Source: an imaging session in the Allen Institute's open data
# Eye movements and drinking rival the pictures in a quiet patch of visual cortex

A mouse runs on a disc and watches a photograph flash on and off, waiting for it to change. In one small patch of its primary visual cortex, the excitatory cells seldom answer that photograph strongly. A typical flash draws a clear response from fewer than one of the 123 cells in view, although weaker, widespread activity still tells the pictures apart.

Against this quiet background, the animal's own acts stand out. A flick of the eye across a blank screen drives the patch about as strongly as a repeated picture does. A small shift of gaze decides whether some cells answer their favourite picture at all. And just after the mouse earns a drop of water, the response to the next flash falls by half or more. The patch does signal that the picture has changed, but it signals this about equally whether the mouse reports the change or misses it.

## The circuit and the experiment

The cells lie 175 µm deep, in layer 2/3. Excitatory neurons here combine visual input from layer 4 with feedback from other cortical areas and higher-order thalamus, under strong local inhibition, and send the result to higher visual areas. In this four-month-old male they carried the calcium indicator GCaMP6f and were imaged 31 times a second.

Eight natural pictures were used. One flashed for 250 ms every 750 ms until another replaced it, and licking after the switch earned water. One flash in twenty was scheduled to be left out. The pictures were fairly new: the mouse had learned the task on another set and had met these in only two earlier sessions. Five minutes of grey screen came before and after the hour-long task, and ten showings of a 30-second film ended the session.

The mouse ran for 85% of the task. It caught 131 of 201 changes in the first 54 minutes, typically licking after 0.51 s, and also licked to 13% of repeats. It then gave up, catching 2 of the last 36.

Two signals describe the circuit. Transients are clear calcium rises in single cell bodies (a few may be thick dendrites), and probably mark bursts of spikes. The neuropil is the mesh of excitatory axons and dendrites between the cells, whose glow reflects pooled local activity. It began to brighten 75–120 ms after a picture appeared. A little screen light also leaked into the microscope, which confirmed the stimulus timing and was subtracted from the picture responses.

Many responses below are given relative to a "settled repeat": the same picture, at least six flashes after a change and well clear of any reward. In the figures, bands are standard errors, as are the bars on the eye-position curves; other error bars are 95% intervals.

## Few cells answer a picture strongly

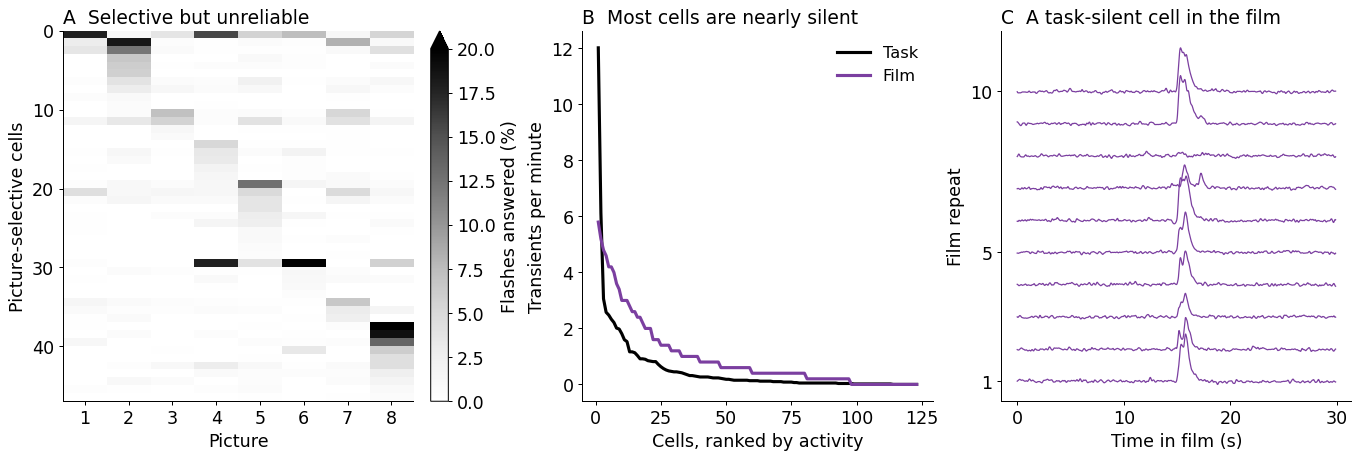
The median cell produced one transient every eight minutes of the task, and ten cells supplied 57% of all transients (panel B). Half of the flashes drew none from any cell. These counts describe strong responses only. Including smaller events quadrupled the median rate, and cells in the dimmest third of the unevenly lit field showed under half the typical rate of those in the brightest.

The transients of 47 cells (38%) distinguished the pictures better than chance, but they did so unreliably (panel A). The median selective cell answered just 3% of the flashes of its preferred picture. Eight cells exceeded 10%, and a single cell reached 83%.

Even so, the graded signals of all the cell bodies identified the picture on 59% of held-out flashes, where guessing gives 12.5%. Transients alone gave 40%. Without the ten most active cells the graded signals still gave 46%, and the pattern of neuropil brightness across the patch gave 82%. Information about the picture is thus spread far more widely than the rare bursts suggest.

The quiet was not simply poor health or fading signal, because the closing film woke the patch up. Fifty-nine cells fired at least three times during its five minutes, against 22 to 32 in five-minute stretches of the task. The film's advantage held when the pupil was similarly wide, and without the first showing, which drew over twice the transients of later ones. Eighteen cells fired at the same moment in at least half of the showings, where chance predicts less than one. The cell in panel C fired five times in the whole task, yet answered one scene on nine showings out of ten.

The likely explanation is narrow tuning combined with a high threshold and adaptation. Eight still pictures, endlessly repeated, seldom contain what a given cell needs, whereas a film offers motion and many more patterns.

One cell broke the pattern. It produced 99 huge, nearly identical bursts, each about 0.6 s long, at 1.2 to 1.4 a minute during both grey screen and task, and none during the film. A guess is that this is the dendritic trunk of a deeper neuron making all-or-none calcium spikes.

## The circuit remembers the last picture

A changed picture drove the neuropil 1.9 times as strongly as a settled repeat (95% interval 1.7–2.0) and recruited 1.5 times as many cells. The neuropil's extra response was mostly spent in a single flash: after missed changes, the second showing was already back to 1.1. Which picture had come before made no detectable difference.

A missing flash excited no cell reliably and did not brighten the neuropil. The neuropil's response to the flash after the gap, however, was 1.3 times its usual size, although the number of responding cells barely rose. The mouse licked to 35% of these flashes, nearly three times its usual rate for repeats.

This is the pattern expected if each picture weakens the synapses it uses and they partly recover during a pause. Hu and colleagues (PLoS Computational Biology, 2021) showed that a network with such depressing synapses solves this task and makes the same mistake after gaps.

The change response also faded over the hour. From the first to the last quarter of the working period it fell from 2.2 to 1.6 in the neuropil and from 2.3 to 1.0 in cells recruited. Repeats fell less, from 1.1 to 0.9 and from 1.2 to 0.8. Growing familiarity, waning thirst and a slow drift of the imaged field could each contribute.

## The size of the response does not predict the lick

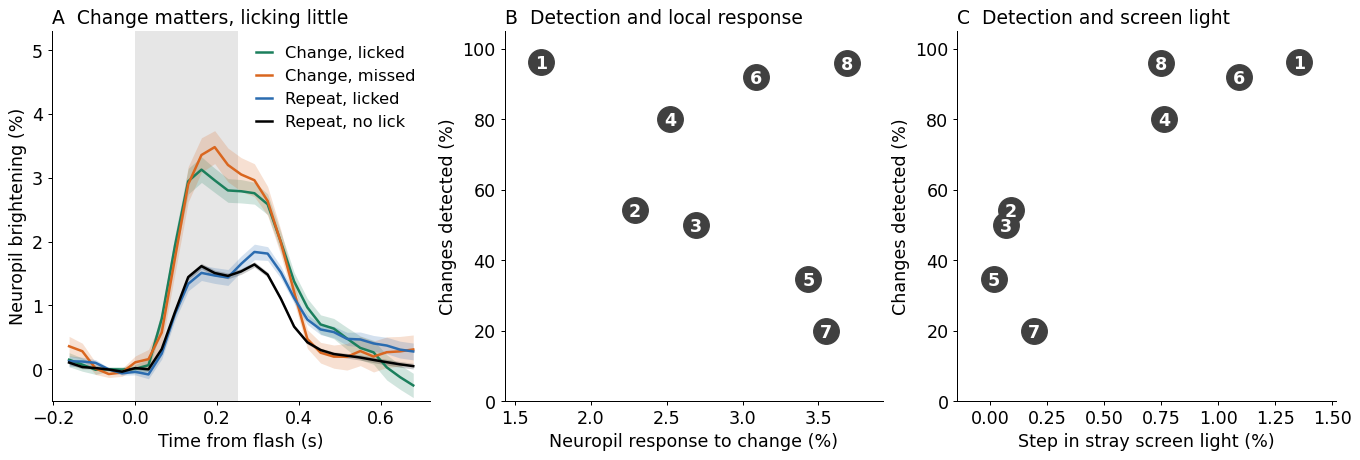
Caught and missed changes evoked much the same response (panel A). Picture for picture, the neuropil differed by 0.1 ± 0.3 percentage points of brightness (mean ± standard error), whereas the change itself added about 1.4, so only a modest difference could have gone unnoticed. The number of cells recruited did not differ either.

Nor did false alarms begin with a false change signal. For the first 220 ms, the 255 repeats that provoked a lick looked like any other repeat. The mouse was running slightly slower beforehand, and the neuropil was marginally brighter, but a clearer excess came only later, during braking and licking.

What did predict the lick was the identity of the new picture. Detection ranged from 20% to 96% across the eight. It bore no clear relation to how strongly each change drove this patch (panel B; r = −0.35, p = 0.39): the two most easily detected pictures gave the weakest and the strongest neuropil responses. The ratio of change response to repeat response did lean the expected way (r = 0.61, p = 0.09), mainly because well-detected pictures gave weak responses when repeated (r = −0.76, one of many comparisons).

The leaking screen light offered an accidental clue (panel C). Although the pictures were matched in overall brightness, four of them shifted the stray light, two up and two down, presumably because they were bright or dark in one region of the screen. The mouse caught 91 of 100 changes to those four, and 40 of 101 changes to the others. Switches from the second group to the first were caught 92% of the time, and the reverse switches 34%. The same four pictures also drew more licks when merely repeated, 16% against 9%.

My guess is that this mouse relied on coarse patches of light and dark, perhaps in a part of the visual field that these cells do not cover. The link was noticed after the fact and rests on eight pictures (r = 0.87, p = 0.01). Hu and colleagues found such one-way differences across mice, and their depressing synapses partly reproduced them.

## The response collapses as drinking begins

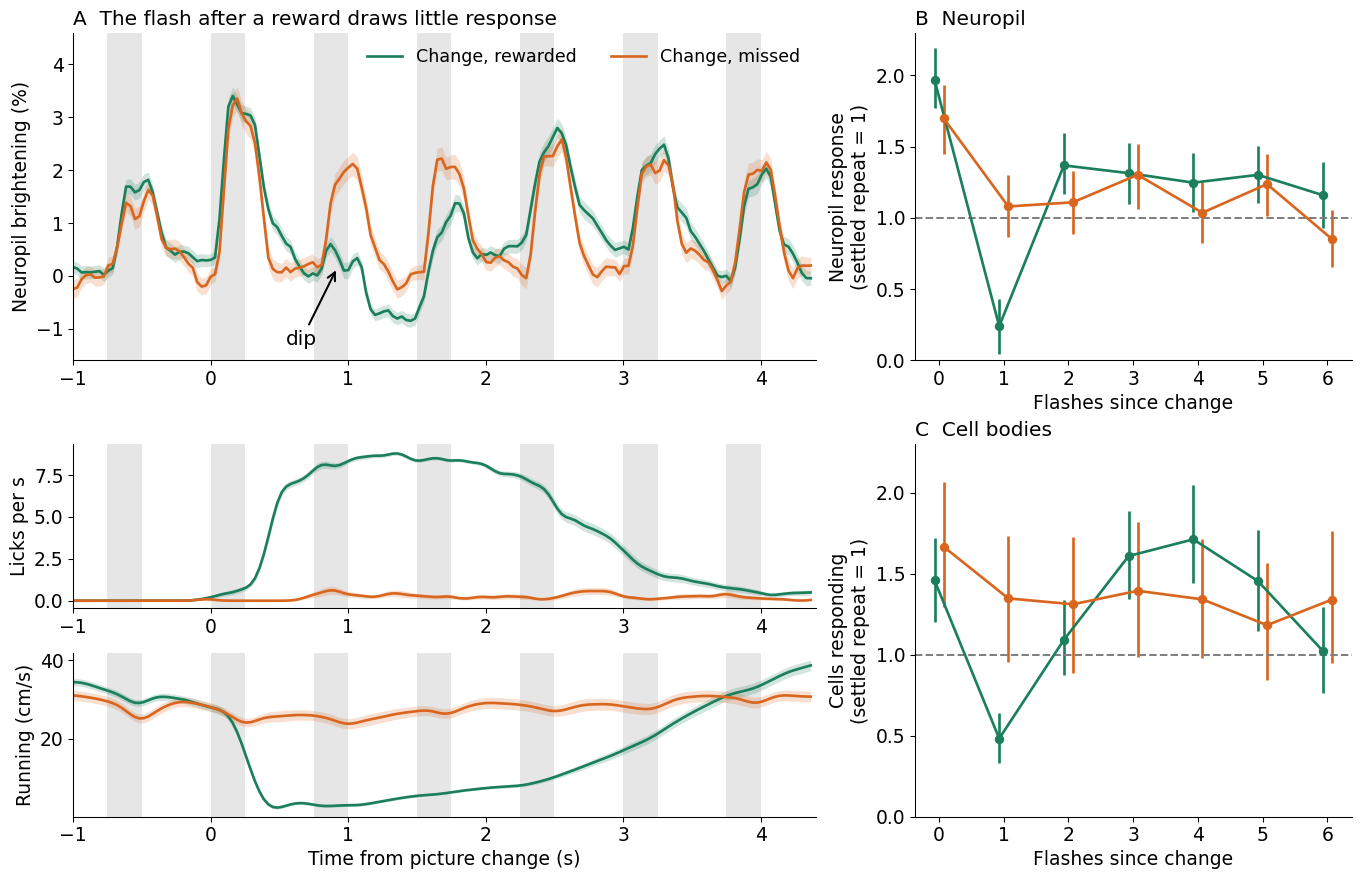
Caught and missed changes parted company one flash later. That flash arrived about a quarter of a second after the water, and the neuropil answered it with only 0.24 of its settled response (95% interval 0.05–0.45). The number of responding cells fell to 0.48. After a miss, the same flash gave 1.08 and 1.35. The neuropil dip appeared for all eight pictures and in the early, middle and late rewards alike.

The neuropil then sank about 1% below its level before the change (panel A). The following flash, about a second after the water, again evoked a full rise of 1.4 times the settled response, but from this lowered floor, so its peak stayed well below that after a miss. The number of responding cells was by then back to normal, although the mouse was still licking about eight times a second and had barely resumed moving. On six occasions when the first flash after the water was omitted, the neuropil dimmed anyway, so part of the dip may be a fall in background activity.

Several simple explanations fall short. Fatigue from the large change response should also follow misses, and it did not. The eye stayed open, and the dip remained when gaze held steady. The brain shifted sideways by only about 2 µm, and by the same amount during false alarms, after which the response was nearly normal (0.88).

Stopping probably explains part of it. When the mouse stood still at other times, mostly after it had given up, the neuropil response dropped to 0.63 and the number of responding cells to 0.57. The dip after reward was significantly deeper than this in the neuropil and in the cells' graded signals, but not in their transients.

Whether water itself matters is unsettled. In 29 false alarms that ran to four or more licks, the mouse nearly stopped and the next neuropil response fell to 0.39, whereas after shorter bouts it stayed near 1.0. The number of responding cells, however, did not clearly fall (0.84). Five free drops, which the mouse was mostly slower to lick, left the next flash intact. The best description is therefore a suppression lasting about a second as the animal halts and starts to drink. The picture was weakened rather than erased: the cells still identified it on 45% of the flashes in the dip.

Electrical recordings in this task have found that reward-related modulation in primary visual cortex is mostly suppressive (Souza and colleagues, Frontiers in Behavioral Neuroscience, 2026). That suppression was concentrated in layer 4 and in presumed inhibitory cells, which hints at a loss of drive more than a pulse of local inhibition. A sudden withdrawal of excitation, including that which accompanies running, would fit what happened here. That mechanism is a guess, since neither layer 4 nor inhibitory cells were recorded.

## Saccades drive the patch without any picture

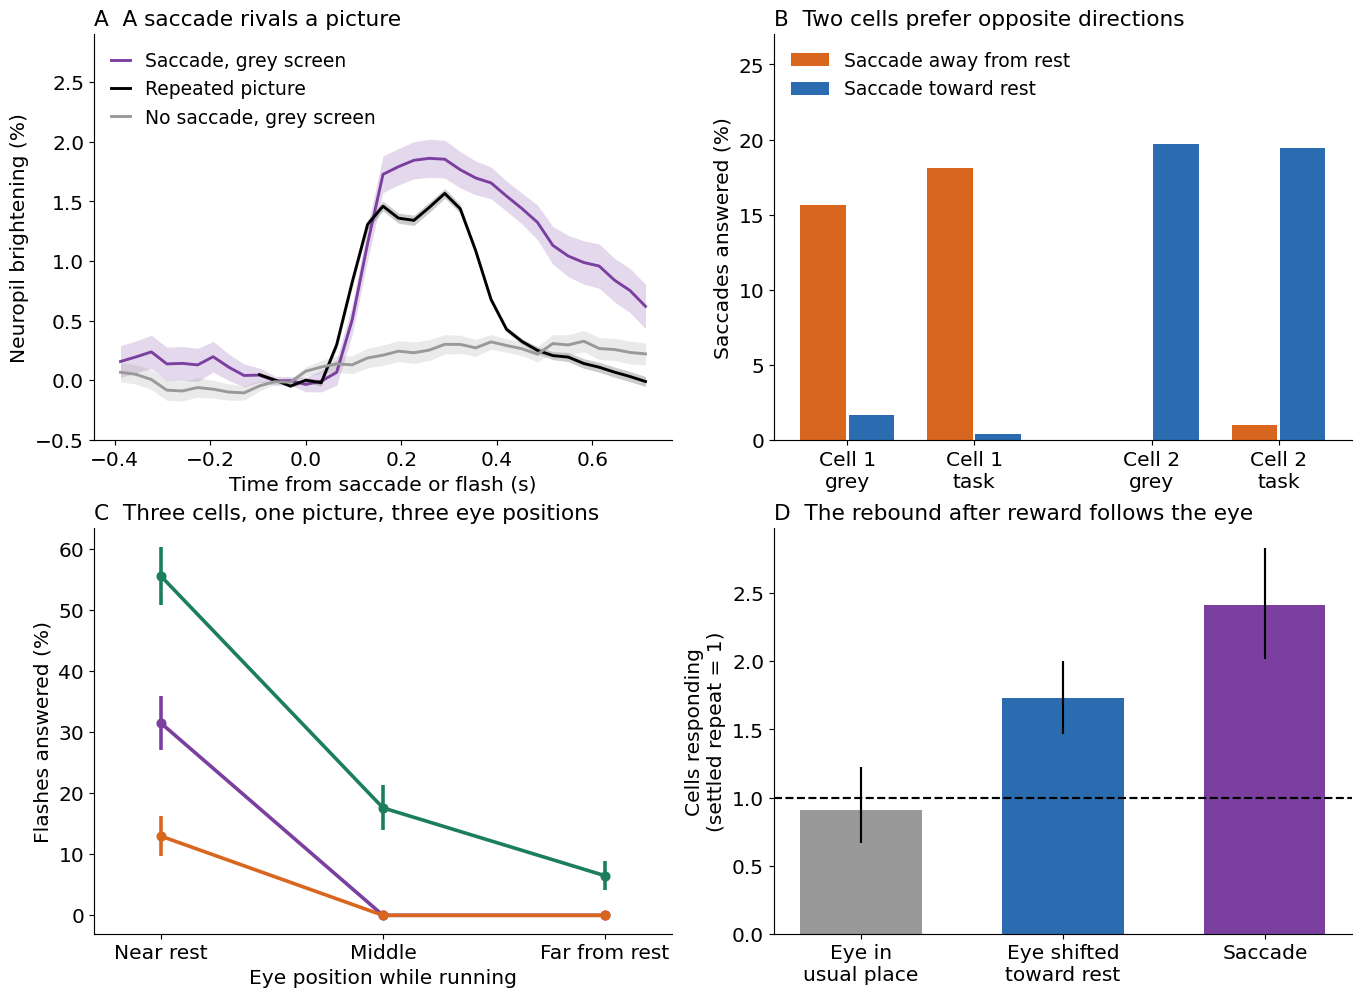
The mouse made about twelve rapid eye movements, or saccades, per minute of the task. During running the eye sat to one side of the position it took at rest, so horizontal saccades can be described as going away from rest or toward it.

On the plain grey screen, 157 saccades brightened the neuropil by 1.7% on average, compared with 1.5% for a settled repeat of a picture (panel A). Moments with similar running, pupil size and brain movement but no saccade gave 0.25%. A saccade recruited 0.93 cells, a repeat 0.68, and the matched moments 0.27. The half-seconds after saccades made up 13% of the grey-screen time but held 47% of its transients. Much of this circuit's apparently spontaneous bursting was thus tied to the eye.

Nine cells were reliably driven, and some cared about direction (panel B). One answered 16% of saccades away from rest and 2% of those toward it. Another answered none of the first kind and 20% of the second. Both kept their preferences across 733 separate saccades during the task. Saccades toward rest recruited about twice as many cells as those away from it on the grey screen, but only 1.2 times as many in the task. They also tended to come with braking, and the others with speeding up, so the preferences may not concern the eye alone.

A saccade within a quarter of a second of a repeated picture raised the neuropil response to 1.7 and the cells recruited to 1.9, about the size of a real change. Yet the mouse was seldom fooled. It licked to 16 of 97 such flashes (16%), against 13% without a saccade. The gap widened when it had not licked for three seconds (26% against 15%), but licking stayed far below the 65% drawn by real changes. The total activity of this patch is therefore a poor guide to what the mouse will report.

Miura and Scanziani (Nature, 2022) showed that mouse visual cortex receives a non-visual, direction-specific saccade signal from the pulvinar, a thalamic nucleus, and that it arrives in the upper layers. That input is a possible source here. One detail counts against it: their responses began before the eye moved, whereas this one appeared about 100 ms afterwards, as a visual response would. Slow calcium signals could hide an early start, but the edges of the screen sweeping across the retina could also contribute.

## Gaze can make cells fluctuate together

Eye position mattered even between saccades. Among the 16 cells that answered their preferred picture on more than 5% of flashes, seven depended on where the eye was pointing, beyond any effect of speed, pupil size or time. One answered 56% of flashes with the eye near rest and 6% with it far from rest. Another went from 31% to none (panel C). Between those positions the pupil moved by only an eighth of its own width.

The simplest cause is that the picture slides across small receptive fields. However, all seven cells favoured the same side, and only one weakly driven cell clearly leaned the other way, so a general change in responsiveness linked to eye position is also possible.

This dependence can make cells look like a team. In general, the cells were only weakly coupled from flash to flash, with a mean pairwise correlation of 0.02 after removing the neuropil glow, which also takes away some truly shared activity. Six cells that preferred picture 8 stood out. Although typically 200 µm apart, they correlated at 0.17 while that picture was showing and at 0.03 during the others. During running without saccades, accounting for eye position cut their correlation to 0.08, whereas accounting for speed and pupil size left it at 0.16. Over all flashes, eye position removed only about a quarter. Up to half of their coordination could therefore come from looking through the same moving eye. Five cells preferring picture 2 were coupled more weakly, at about 0.1, and gaze explained little of that.

Gaze can also account for a rebound that follows the drinking dip. On the third and fourth flashes after a caught change, 1.7 times the usual number of cells responded, against 1.4 after a miss, which might suggest that reward enhances vision. But the eye shifts toward rest during drinking and often jumps as running resumes. The rebound was 2.4 with a saccade and 1.7 with the eye displaced. With the eye steady in its usual place it was absent, at 0.9 (panel D). Eye and legs move together here, so the return to running may share the credit.

## What this patch does

In this one session in one mouse, layer 2/3 carried an account of which picture was present, in rare strong responses and widespread weak ones, with extra weight on a picture that had just appeared. That account depended heavily on where the eye pointed, whether it had just moved, and whether the animal had just stopped to drink. These are associations, and they do not show whether the mouse needed these cells for the task. They do show that the size of a burst of activity here is ambiguous: it can mean that the world has changed, or that the mouse has moved its eye.

